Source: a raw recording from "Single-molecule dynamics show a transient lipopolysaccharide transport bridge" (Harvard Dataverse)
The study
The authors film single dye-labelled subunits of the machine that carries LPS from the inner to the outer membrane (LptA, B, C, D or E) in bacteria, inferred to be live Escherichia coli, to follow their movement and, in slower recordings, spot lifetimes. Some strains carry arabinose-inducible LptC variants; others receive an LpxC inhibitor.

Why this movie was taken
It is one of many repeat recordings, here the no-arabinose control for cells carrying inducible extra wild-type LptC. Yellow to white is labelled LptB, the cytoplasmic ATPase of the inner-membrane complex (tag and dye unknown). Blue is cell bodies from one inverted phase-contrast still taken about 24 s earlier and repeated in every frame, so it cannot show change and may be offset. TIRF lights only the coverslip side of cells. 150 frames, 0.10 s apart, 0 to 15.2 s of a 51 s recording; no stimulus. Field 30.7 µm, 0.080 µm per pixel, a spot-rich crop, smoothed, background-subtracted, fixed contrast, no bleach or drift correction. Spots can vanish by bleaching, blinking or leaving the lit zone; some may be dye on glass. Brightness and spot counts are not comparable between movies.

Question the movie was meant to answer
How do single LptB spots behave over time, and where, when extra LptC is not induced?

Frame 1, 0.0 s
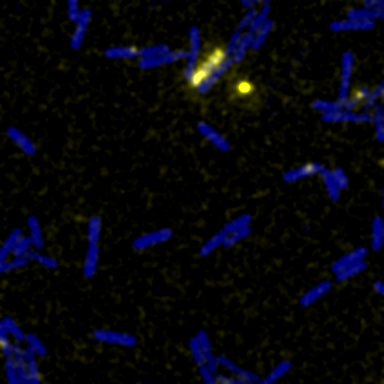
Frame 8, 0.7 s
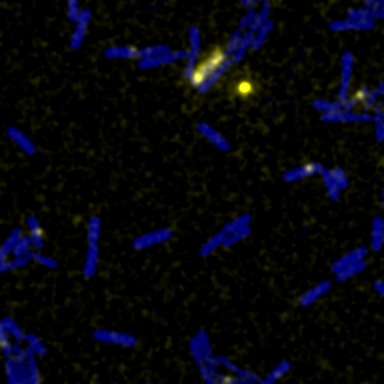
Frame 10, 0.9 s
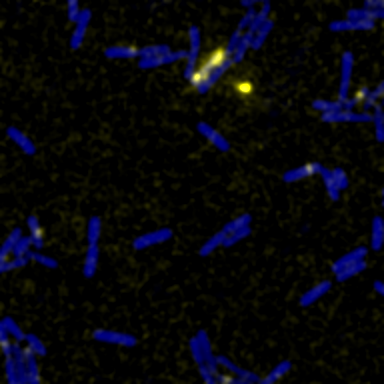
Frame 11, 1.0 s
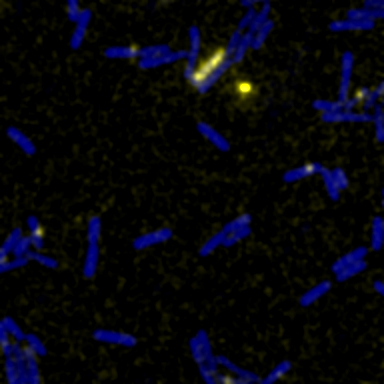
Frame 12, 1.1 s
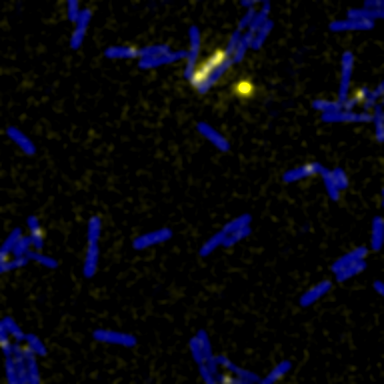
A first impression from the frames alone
One LptB focus is held, wanders, then is held again at a second site for the rest of the movie. Seen: the focus keeps one place to about 3.8 s, wanders and dims, is dark near 4.5-4.7 s, returns weak and mobile, and from 6.0 s sits about half a micrometre away until 15.2 s. Its brightness is similar at both sites and two foci are never lit together. Established: bridged LptB2FGC should be nearly still and unbridged complex should diffuse. Inference: one complex left one LptA bridge and joined another, so the same molecule can reuse the transport machine. The second hold, over 9 s and still running at the end, outlasts the first, which was already running at the start. A dark gap and a last step of over 0.4 µm in 0.1 s leave room for a second dye.

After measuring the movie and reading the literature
One LptB spot stops, wanders, then stops elsewhere
In one bacterium a glowing spot of LptB, part of the machine that exports lipopolysaccharide, sat still for nearly four seconds, wandered for about two seconds with a brief dark gap, then sat still half a micrometre away for at least nine seconds; this may be one complex released and caught again, but a second dye and the cause of the stops were not settled.

Two limits come first. The test that would show what holds the spot, LptA depletion, was not offered. And pairs of nearby holds are no commoner in six movies than random timing gives (3 seen, about 3.3 expected). What follows concerns one event, 1 of 140 long tracks.

The LPS transport machine must link an ATP-driven complex in the inner membrane to a translocon in the outer membrane through LptA. A linked complex should barely move; a free one should diffuse. The first reader saw one LptB focus hold, wander and hold again, and read it as one complex using two bridges.

The observation is real. Fits give a hold in frames 1-38 and a second in frames 60-150, 0.51 µm apart. At both, scatter is 22-34 nm and the mean squared displacement is flat with lag. Between them the focus moves with an apparent diffusion coefficient of about 0.04-0.07 µm²/s (inference), and is dark in frames 45-47. Brightness at the two sites is the same, and the unlit site never rises above noise. A bright bead shows no jump, and smoothing or background subtraction cannot move a focus in time. The excerpt cuts both holds, so they are minimum durations.

Is it one molecule? More likely than not, about 70%. It dims towards one side of the cell and brightens again nearby, as a molecule rolling out of the lit zone would, though that link is weak. New spots are rare, about 1% for this cell in half a second. Against it: the dark gap, a last step of 463 nm in 0.1 s (steps that long are 3 of 568 elsewhere), selection from many tracks, and the chance test. The gradual fade does not settle it, because hold endings in crowded movies also look gradual.

Does it repeat? Not as a continuous track in five other movies, three uninduced and two induced, although most injected copies were found. A hold with a mobile stretch occurs in 32 of 78 held tracks.

Are the holds bridges? Untested. The source title says the bridge is transient, but the paper could not be opened. From memory, it reports bridges lasting 5-10 s, which would make this path expected. The nearest paper I opened, ExTrack, analyses bound-diffusive-bound paths of PBP1b and RodZ in E. coli; what is left as new is only that one LptB focus does it.

Verdict: a clear single example of a known kind of behaviour. Serial use of two bridges is allowed but not shown.

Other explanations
1. A second dye replaces the first, in the dark gap or at the last step (about 25-30%). For: dark frames 45-47; a 463 nm step has a probability near 0.0005 at D 0.07 and 0.005 at D 0.1; two-hold pairs are no commoner than chance timing; the event was picked from about 140 tracks. Against: new tracks start at 0.0076 per µm² of cell per s, about 0.9% for this cell in 0.5 s; equal brightness; only one focus at any time; return close to where it vanished. The null in a check keeps both holds in the same cell and ignores the visible wander, so it does not by itself show replacement. Steps of 460 nm or more occur in 3 of 568 steps of other mobile tracks, possibly with mislinks.
2. Same molecule, but a hold is not a bridge: trapping by another envelope structure, slow membrane patch, non-functional or aggregated label (about 30%, within the one-molecule case). For: nothing here reports LptA or LptD. Against: nothing decisive without LptA depletion.
3. Stage, drift or cell movement (under 2%). Against: the bead did not jump.
4. Dye stuck on glass (under 3%). Against: the focus is inside a cell, moves and re-stops.
5. Blinking without movement (under 1%). Against: 0.51 µm shift and a visible wander.

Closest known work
- Nearest that I opened: PMC9997658 (ExTrack; passages). Same: single E. coli envelope proteins (PBP1b, RodZ) seen by TIRF going bound, diffusive, then bound again, with rebinding distances analysed over many tracks. Differs: cell-wall machinery, shorter bound times. Left as new: only that one LptB focus shows such a path.
- PMC10842706 (source; could not be opened). Same: single LptB tracking and, by its title, a transient bridge. Unknown: whether re-engagement of one molecule is shown.
- PMC7089770 (PBP2; passages opened). Same: slow exchange between bound and diffusive states, and discussion of re-encountering sites. Differs: another protein; exchange from population rates.
- PMC11458178 (LptB2FGC, opened): the only match was its citation of the source.
- PMC10794137 (opened): Lpt structure and inhibitors; no single-molecule tracking in the passages returned.
- PMC8727689 (not opened, seen in search): bulk Lpt complex stability.

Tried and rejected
- First ROI and first bead box were at wrong coordinates; both corrected.
- Automated search for continuous two-hold tracks in five further movies found none, with injected copies recovered.
- Chance test with randomised hold times: no excess of hold pairs, which counts against a general claim of re-engagement.
- The gradual fade as proof against bleaching was weakened: other hold endings show 0-2 intermediate frames in main and the sparser endings, but 1-9 in crowded movies.
- Stage jump, saturation, repeated frames and two simultaneous foci were tested and excluded.
- Brightness as a dye count: isolated spots in main range from about 48 to 116, so a unit level could not be fixed and one versus two dyes per LptB dimer stays open.
- Not available: frames after 15.2 s, raw unsmoothed data, LptA depletion.

